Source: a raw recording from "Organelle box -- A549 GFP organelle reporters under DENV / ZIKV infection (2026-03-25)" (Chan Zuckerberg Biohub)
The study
Live A549 human lung adenocarcinoma cells, each well carrying one GFP-tagged organelle marker (NPM1, H2BC21, ACTB, SLC3A2 or G3BP1), were imaged in 3D every 6 h on a spinning-disk confocal, in two uninfected wells, a Dengue-virus well and a Zika-virus well.

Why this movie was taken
It is one of 9 fields from the Dengue well (C2) with the H2BC21 marker, part of a collection for comparing organelles with and without infection; it was not chosen for what it shows. Left: GFP-tagged H2BC21, a histone marking chromatin, as a maximum projection that may not span the cells' whole depth (gamma 0.7, fixed contrast; the brightest parts can saturate). Right: one plane of label-free phase, reconstructed from brightfield, same field. Four frames, at 0, 6, 12 and 18 h after the first; filming began a few hours after virus was added, dose not given. 0.353 µm per pixel. No channel reports which cells are infected. Cells can move, divide or detach unseen between frames; bleaching, drift and focus are uncorrected. Fields of one well may overlap and are not independent replicates.

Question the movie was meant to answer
Do the chromatin, nuclei and overall appearance of cells in a Dengue-exposed well change over 18 h, and if so, does this differ from uninfected and Zika-exposed wells?

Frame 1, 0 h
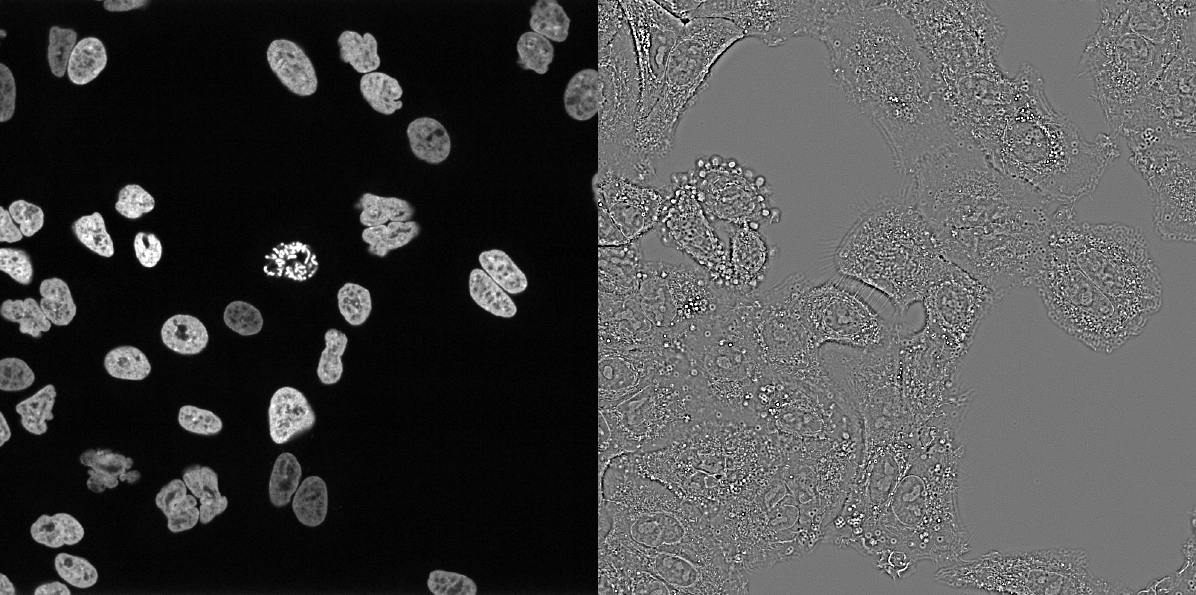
These A549 lung epithelial cells carry GFP on histone H2BC21, a core part of the nucleosome, so the signal maps how DNA is packed. Chromatin fills the interphase nuclei unevenly, and the dark holes are mostly nucleoli, where ribosomal genes are transcribed and histone is sparse. Dengue is an RNA virus that replicates on remodelled ER membranes in the cytoplasm, although other work places its capsid and NS5 proteins in the nucleus and reports capsid binding histones. The experiment asks whether exposure alters chromatin, nuclear shape or cell survival.

A few hours after virus was added, most cells are spread in a patchy sheet with intact interphase nuclei. One cell is entering mitosis: its chromatin has condensed into separate, intensely bright rods, fitting late prophase or prometaphase, so the population is still cycling. Several nuclei are deeply lobed, and one is ragged with small outpouchings. Imperfect earlier divisions could explain these, as is common in cancer lines; early infection cannot be assigned. A small cluster of cells is contracted and covered in surface blebs, over compact, bright but unfragmented nuclei. This suggests stress or early death, though blebbing can be reversible. Without an infection reporter, this frame is the baseline.

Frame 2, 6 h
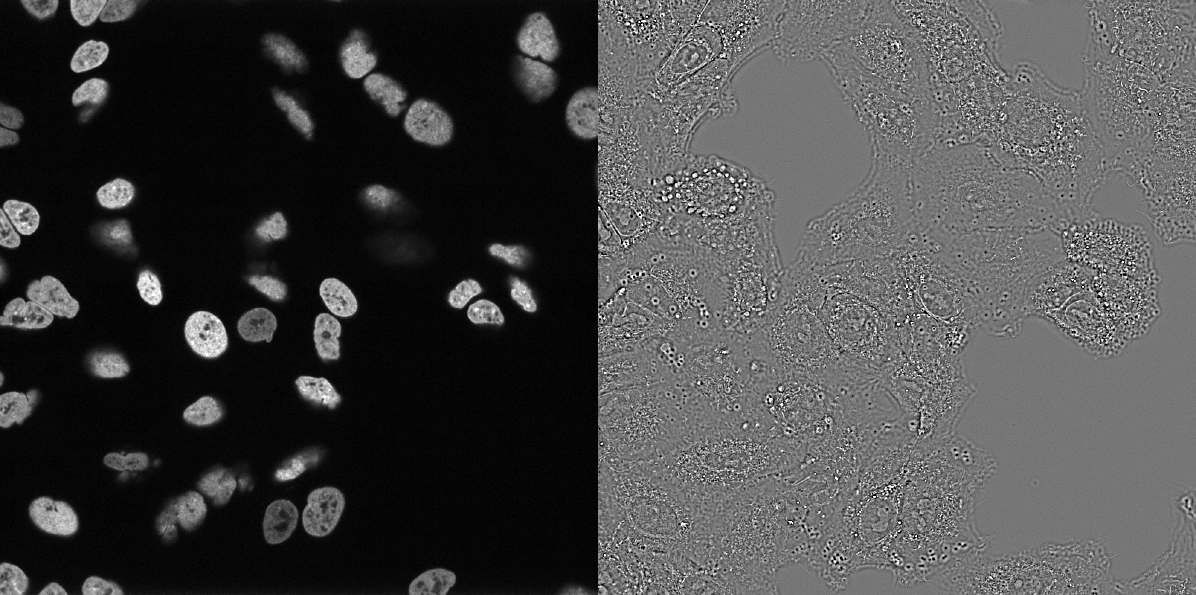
The population keeps cycling and spreading, with no sign of widespread death. The mitotic cell's condensed chromosomes are gone, and two small interphase nuclei lie about 21 µm apart at its former position, so it probably completed division, decondensed its chromatin and rebuilt its nuclear envelopes. In the isolated island at the sheet's edge, two closely paired nuclei have become four smaller ones. A large nucleus bordering the upper gap has likewise given way to two of about half its area, and the largest nucleus of the lower sheet probably did the same. All these mitoses fell between frames.

The blebbed cluster has partly flattened and re-spread, with three nuclei still in place; its uppermost cell remains crowded with round bodies, and the narrow cell with the compact nucleus keeps a few at its margin. Blebs form when cortical actomyosin pressure lifts the membrane and retract as the cortex reassembles, so reversible blebbing now looks more likely than early death.

The ragged nucleus keeps small satellite bodies, consistent with longstanding missegregation. Several nuclei look smooth and blurred because they lie partly outside the focal range, so chromatin loosening cannot be inferred. Nothing here is specific to dengue.

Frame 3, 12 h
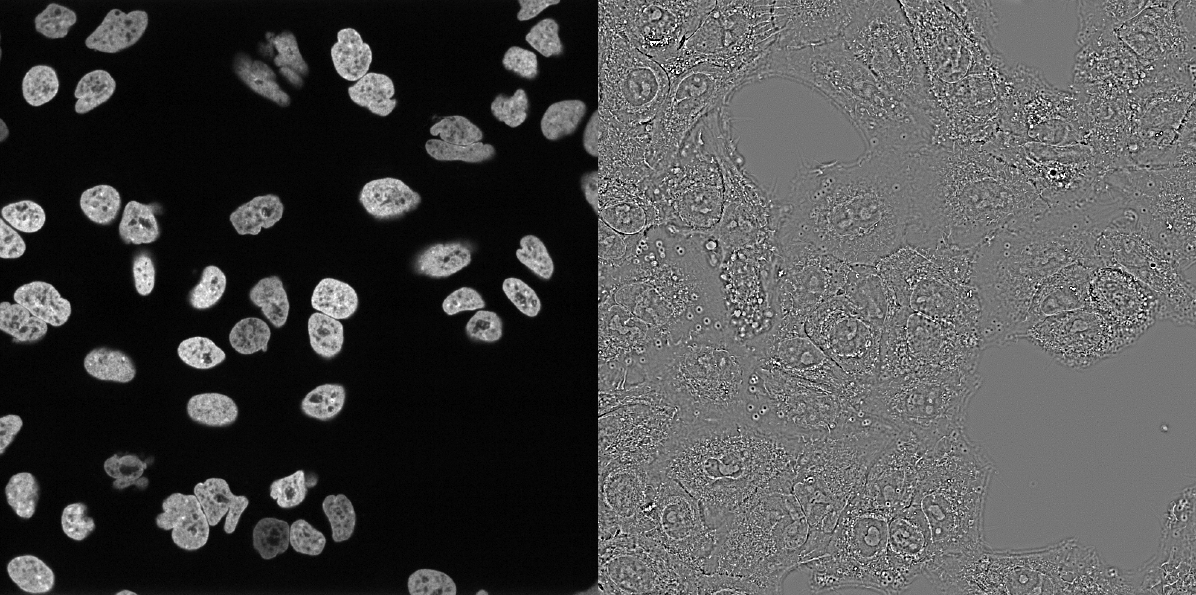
The population keeps dividing and closing its sheet, with no visible wave of death. A large, bright nucleus near the sheet's centre has been replaced by two smaller ones of similar brightness. Large nuclei at the lower edge and lower left have probably also given paired daughters, although every mitosis fell between frames. Spreading cells have cut the cell-free gap beside the formerly blebbed cluster to roughly half its 6 h area, and the cluster's cells now lie within the sheet.

Within that cluster, the uppermost cell, crowded with round bodies at 6 h, now looks smoother. The narrow cell, a member of the original cluster that had mostly calmed by 6 h, is packed with them again around a compact but intact nucleus. The bodies resemble the earlier surface blebs, though where cells crowd together one phase plane cannot tell blebs from internal vesicles. Individual cells therefore seem to switch in and out of this state, which suggests reversible cell-by-cell stress and not progressive loss.

Nuclei that were blurred at 6 h again show nucleoli and chromatin texture, mostly because they are back in focus. The ragged nucleus keeps its satellite bodies without disintegrating, which fits persistent envelope or segregation defects better than apoptosis. None of this identifies dengue infection.

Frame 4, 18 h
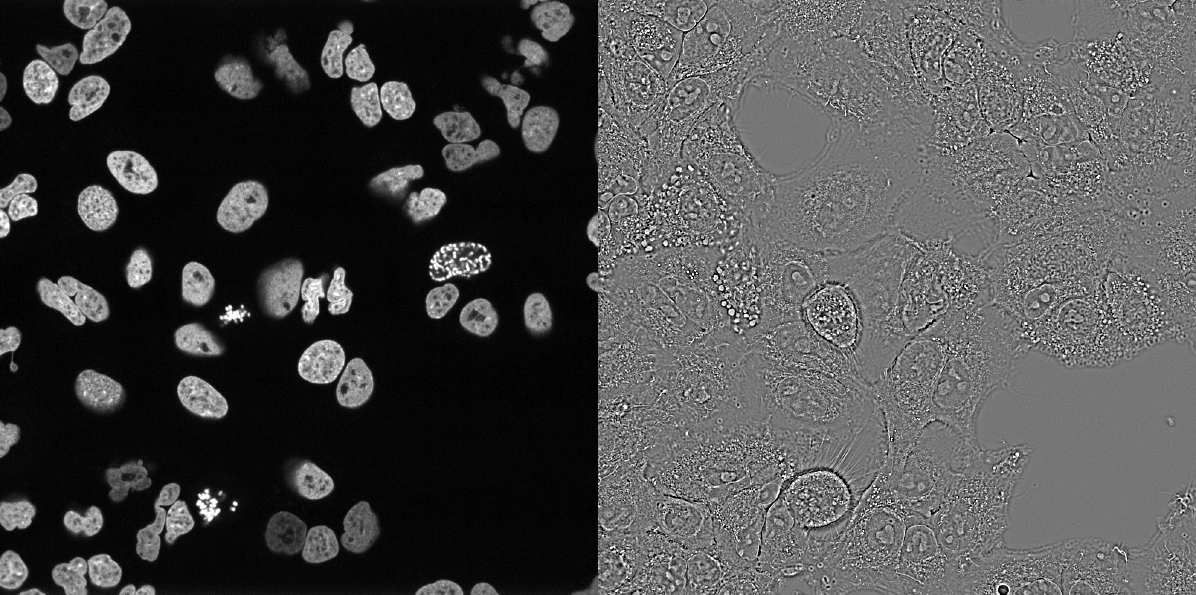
Cell division is caught in the act. Two cells have rounded up, each holding a cluster of intensely condensed chromosomes, probably at prometaphase. Smooth outlines, and retraction fibres beside the lower one, favour mitosis over apoptosis; the chromosome sets may be only partly captured because rounded cells are tall. A third cell looks like late prophase, its chromatin condensed into discrete pieces within a still oval nucleus. Two adjoining nuclei near the top have become four smaller ones, so both probably divided, as did a large nucleus above the late-prophase cell, now replaced by two. Three mitoses in one snapshot are too few to show a mitotic delay.

Abnormal nuclei persist: at the left edge, a chromatin thread tethers a small body to its nucleus, as a lagging chromosome or a herniated envelope could produce, and the ragged nucleus survives.

The narrow cell remains packed with round bodies over an intact nucleus. The cluster's uppermost cell, smooth at 12 h, is crowded again, so this state recurs in the same cells. A cell bordering the large gap, already granular at its margin, now has more of them. At upper right, another packed cell lies over a blurred nucleus with several small satellites. That cell may be dying, but its chromatin is not hypercondensed and micronuclei would look similar. A dengue effect remains possible, but needs the control wells.

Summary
These A549 cells carry GFP on a nucleosome histone, so the signal follows chromatin through the cell cycle. Over 18 h the population mostly cycled, divided and closed gaps. At 0 h one still-flat cell had condensed its chromosomes, and by 6 h two small interphase nuclei lay near its position. Further divisions, inferred from nuclei replaced by smaller pairs, occurred before 6, 12 and 18 h. Nuclei in the field rose from the mid-40s to the mid-60s, though some may have migrated in, and cell-free area fell from about 25% to 10%. At 18 h two rounded cells were probably in prometaphase, and a flat cell was in late prophase, condensing chromatin before rounding.

A blebbed cluster at 0 h had partly re-spread by 6 h. Two of its cells then relapsed: the narrow one was packed with round bodies at 12 and 18 h, and the uppermost was crowded at 6 h, smooth at 12 h and crowded again at 18 h. One blurred nucleus with satellites at 18 h, in another packed cell, is the only candidate death.

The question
In this Dengue-exposed field, chromatin changed mainly with the cell cycle (0 and 18 h), and interphase nuclei kept nucleoli and normal texture. There was no progressive condensation, chromatin margination or widespread death by 18 h. The smooth nuclei at 6 h were out of focus; sharpness also dropped at 6 h in three uninfected fields and one Zika field. Comparison with those fields and one other Dengue field shows no clear difference. Mitoses and rising nuclear counts occur in all, and nuclear area and chromatin texture overlap at 18 h. Blebbing is not specific to virus: an isolated uninfected cell was covered in blebs at 0 h and kept some through 18 h, and other uninfected cells carried clusters of round vesicles. Lobed nuclei also occur without virus. Ragged, fragmented nuclei looked more frequent in the other Dengue field, but that field is more crowded and the sample is too small to judge. Without an infection marker, absence of an effect could also mean few infected cells or too early a time. In other work on A549 cells, a dengue-induced ER-stress signal (eIF2α phosphorylation) was detected at 24 h and rose later (PMC2045667).

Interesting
1. Blebbing and crowding with round bodies recur in the same small group beside the upper gap. The narrow cell there kept a compact, intact nucleus of about 110-125 µm² throughout and showed no sign of dividing. This could be chronic stress, vacuolation or infection, although uninfected cells also bleb. I am fairly confident of the recurrence, unsure of the cause. Imaging every few minutes with dye for endosomes and membrane integrity, then staining for viral envelope protein, would separate these.

2. The ragged nucleus persisted for 18 h, and at 18 h a chromatin thread tethered a small body to another nucleus. Missegregation or weak envelopes are likely. I am confident of the shapes, not their origin. Lamin and cGAS staining could show envelope rupture and innate DNA sensing, which might alter antiviral responses.

3. Some nuclei stayed dimmer than neighbours, including one lower-field nucleus that is dim throughout and dims slightly further from 0 to 18 h. Another, in mid-field, was dim from 0 to 12 h; by 18 h it was gone and a mitotic cell lay about 9 µm away, so dim cells probably still divide. Dimness may reflect tag expression or DNA content, with focus contributing. I am moderately sure. DNA staining and full-depth integrated intensity would test it.

